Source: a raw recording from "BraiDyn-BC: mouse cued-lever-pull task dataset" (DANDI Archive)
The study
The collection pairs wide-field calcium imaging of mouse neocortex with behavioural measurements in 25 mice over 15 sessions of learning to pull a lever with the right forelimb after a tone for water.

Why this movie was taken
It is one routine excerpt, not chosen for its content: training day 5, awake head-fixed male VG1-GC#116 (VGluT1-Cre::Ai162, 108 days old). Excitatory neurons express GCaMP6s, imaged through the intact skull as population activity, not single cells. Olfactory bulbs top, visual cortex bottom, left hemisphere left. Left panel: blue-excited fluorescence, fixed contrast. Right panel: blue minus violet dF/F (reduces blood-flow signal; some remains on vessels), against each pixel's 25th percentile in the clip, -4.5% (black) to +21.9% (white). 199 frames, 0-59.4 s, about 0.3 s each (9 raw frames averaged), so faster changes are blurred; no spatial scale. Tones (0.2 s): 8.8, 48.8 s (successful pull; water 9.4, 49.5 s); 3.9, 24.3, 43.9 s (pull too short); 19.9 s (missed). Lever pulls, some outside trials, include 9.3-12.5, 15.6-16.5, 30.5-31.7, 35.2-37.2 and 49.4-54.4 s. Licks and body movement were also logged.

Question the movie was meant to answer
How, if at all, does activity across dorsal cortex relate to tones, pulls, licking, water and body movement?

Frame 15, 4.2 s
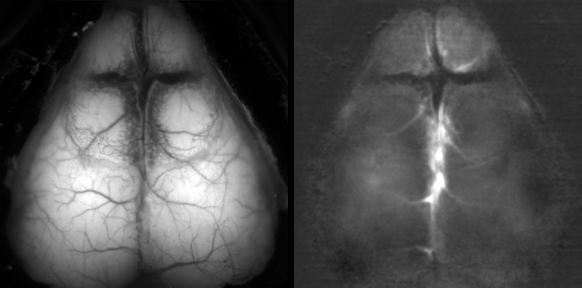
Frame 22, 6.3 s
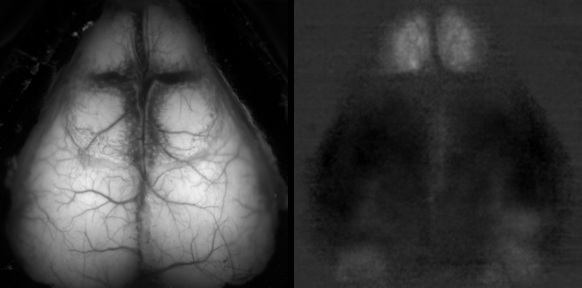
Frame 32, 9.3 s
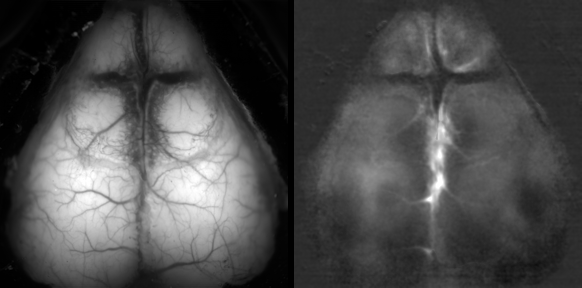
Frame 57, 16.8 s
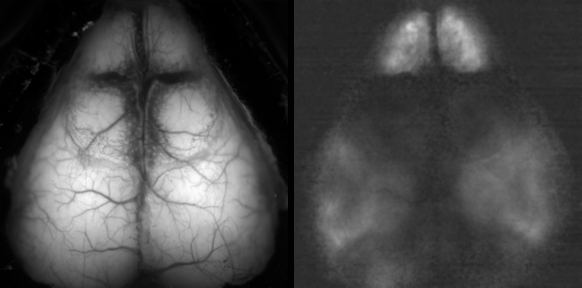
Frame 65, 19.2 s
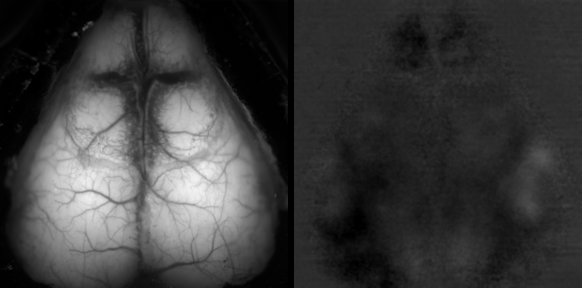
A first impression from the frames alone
Ordered handover from left central to right parietal cortex that outlasts licking and pulling. Seen: after the missed tone at 19.9 s and the too-short trials, left central cortex leads within about 1 s, then a right parietal territory matches or overtakes it. After the 24.3 and 43.9 s tones the compact right focus leads once licking and pulling have stopped. The right side is ipsilateral to the working limb, so direct right-forelimb feedback is a poor explanation. Inference: bracing or repositioning of the left limbs, a postural rebound, or an internal sequence started by the tone. The missed trial shows a lever pull is not needed.

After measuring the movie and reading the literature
Left-to-right cortex order here does not generalise
In this one-minute clip a patch on the left of a mouse's brain surface peaks soon after each of six tones and a patch further back on the right peaks a little later, but across four other clips the right-after-left shift appears in only 8 of 17 tones, so it may simply reflect which limbs the mouse moved, which was not measured here.

The deciding test, tracking of all four limbs, could not be run, so the cause is untested. What follows separates what is seen from what is inferred.

Seen. The mouse pulls with its right forelimb, and after each of six tones in this clip a left central site peaks before a right posterior site (6 of 6, median lag 0.6 s). A clear two-step handover, above 3% each way, occurs in 4 of 6. The right site is about 18 pixels further back and 15 closer to the midline than the mirror of the left one. The index holds without the two trials that drew attention to it (p=0.044, uncorrected).

Could the processing have made it? The order is present in blue fluorescence alone, so the violet subtraction did not create it; blood absorption in blue is not fully excluded. Averaging nine frames cannot reverse an order but makes the two one-frame lags unreliable, and slow GCaMP6s decay prolongs the late phase. The display floor clips the left site before some tones, which can alter half-rise times. The clip is one minute of a 30-minute session.

What failed. The right site leads before licking and pulling stop in the 43.9 s trial and during the pull in the 8.8 s trial. The missed trial is near-symmetric, without the compact right focus, and includes licking; 'missed' means no pull above 1 mm in 1 s. In four other task movies the index is positive in 8 of 17 tones (p=0.93). Only day 3 of the same mouse reaches p<0.05, and it lacks the early left lead.

Inferred, about 60%: movement somatotopy, with the right site as left hindlimb/trunk cortex during bracing or resettling. Right excess also appears during sustained pulls and outside tone windows. Against this reading: the clearest right excesses at 26.7 and 46.2 s fall in low-load bins (0.6 and 0.4), uncued pulls do not reproduce the handover on average (one of three here does), the tone index exceeds the uncued one in 4 of 5 movies, and a resting movement bout did not lateralise. These leave some room for a cue-linked sequence, but the failure in other movies keeps it near 8%.

Nearest known: sequential hemisphere activity with sequential forelimb presses (PMC8387156). What is left as new is a later right posterior peak in a one-lever task, in one clip. The source paper does not report it in the parts read.

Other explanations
1. Left forelimb pushing on its rest (right forelimb/border cortex). For: on day 3 the right forelimb site exceeds the left by 8.0% at 5.1 s and 6.2% at 12.0 s. Against: the right focus here is behind and medial to the mirrored forelimb site. About 18%; limb tracking needed.
2. Internal tone-started sequence. For: index positive in 6 of 6 tones here; tone index above uncued-pull index in 4 of 5 movies. Against: 8 of 17 tones elsewhere; one of three uncued pulls here (35.2 s) shows the order, left peak 36.6, right 37.2 s. About 8%; needs passive tones with limb tracking.
3. Feedback from the right limbs to an ipsilateral posterior focus. For: such a focus exists in anaesthetised rats (PMC3400596). Against: those responses are smaller than contralateral ones and about 20 ms in latency; here right exceeds left by up to 10% about 1 s after the left asymmetry. About 4%.
4. Chance selection of a one-minute excerpt, no consistent order at all. For: pooled p=0.93 elsewhere. Against: p=0.044 without the trials that suggested it. About 6%.
5. Blood-flow or display artefact. Against: order present in blue alone, though blue also carries blood absorption. About 4%.

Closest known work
PMC8387156 (nearest; passages opened): wide-field GCaMP6s in head-fixed mice pressing with one forelimb then the other; one motor hemisphere peaks, then the other. Same: ordered activity between hemispheres. Differs: instructed bimanual sequence in forelimb motor areas. Left as new here: only a posterior right site peaking later in a one-lever task, in one clip, with cause unknown.
PMC9671502 (passages opened): lever-pulling mice; right upper-limb cortex rises around spontaneous left-paw movements. Same: non-task limb movement engages right limb cortex. Differs: pre-movement activity, no tone, no left-then-right order.
PMC3400596 (passages opened): rat ipsilateral paw stimulation activates a posterior somatosensory focus. Differs: anaesthetised, passive, milliseconds.
PMC12307678 (opened): source data, no such analysis.
PMC12370711, PMC12779545 (search results only).

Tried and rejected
Violet estimate at the right site was invalid at 43.9 s because the left panel is clipped there; redone with unclipped pixels. A crude deconvolution was cut off in the output and not used. Centre-of-mass timing: right-posterior later than left-central in 6 of 6 here but 9 of 17 elsewhere; right posterior also later than its own mirror in 6 of 6 here and 8 of 17 elsewhere. Uncued pulls as control, onset-aligned and shifted -0.6 to +0.9 s: mixed signs (e.g. mouse 129 -4.0 to +2.1), few events, alignment to tone unclear, so they neither prove nor exclude a role for the tone. ROIs in other mice were placed by midline and approximate outline shift, not atlas; misplacement could hide a repeat. First resting-movie script failed, rerun in a check. Not run: limb tracking, passive tones, whole-session averages (not in the data provided).

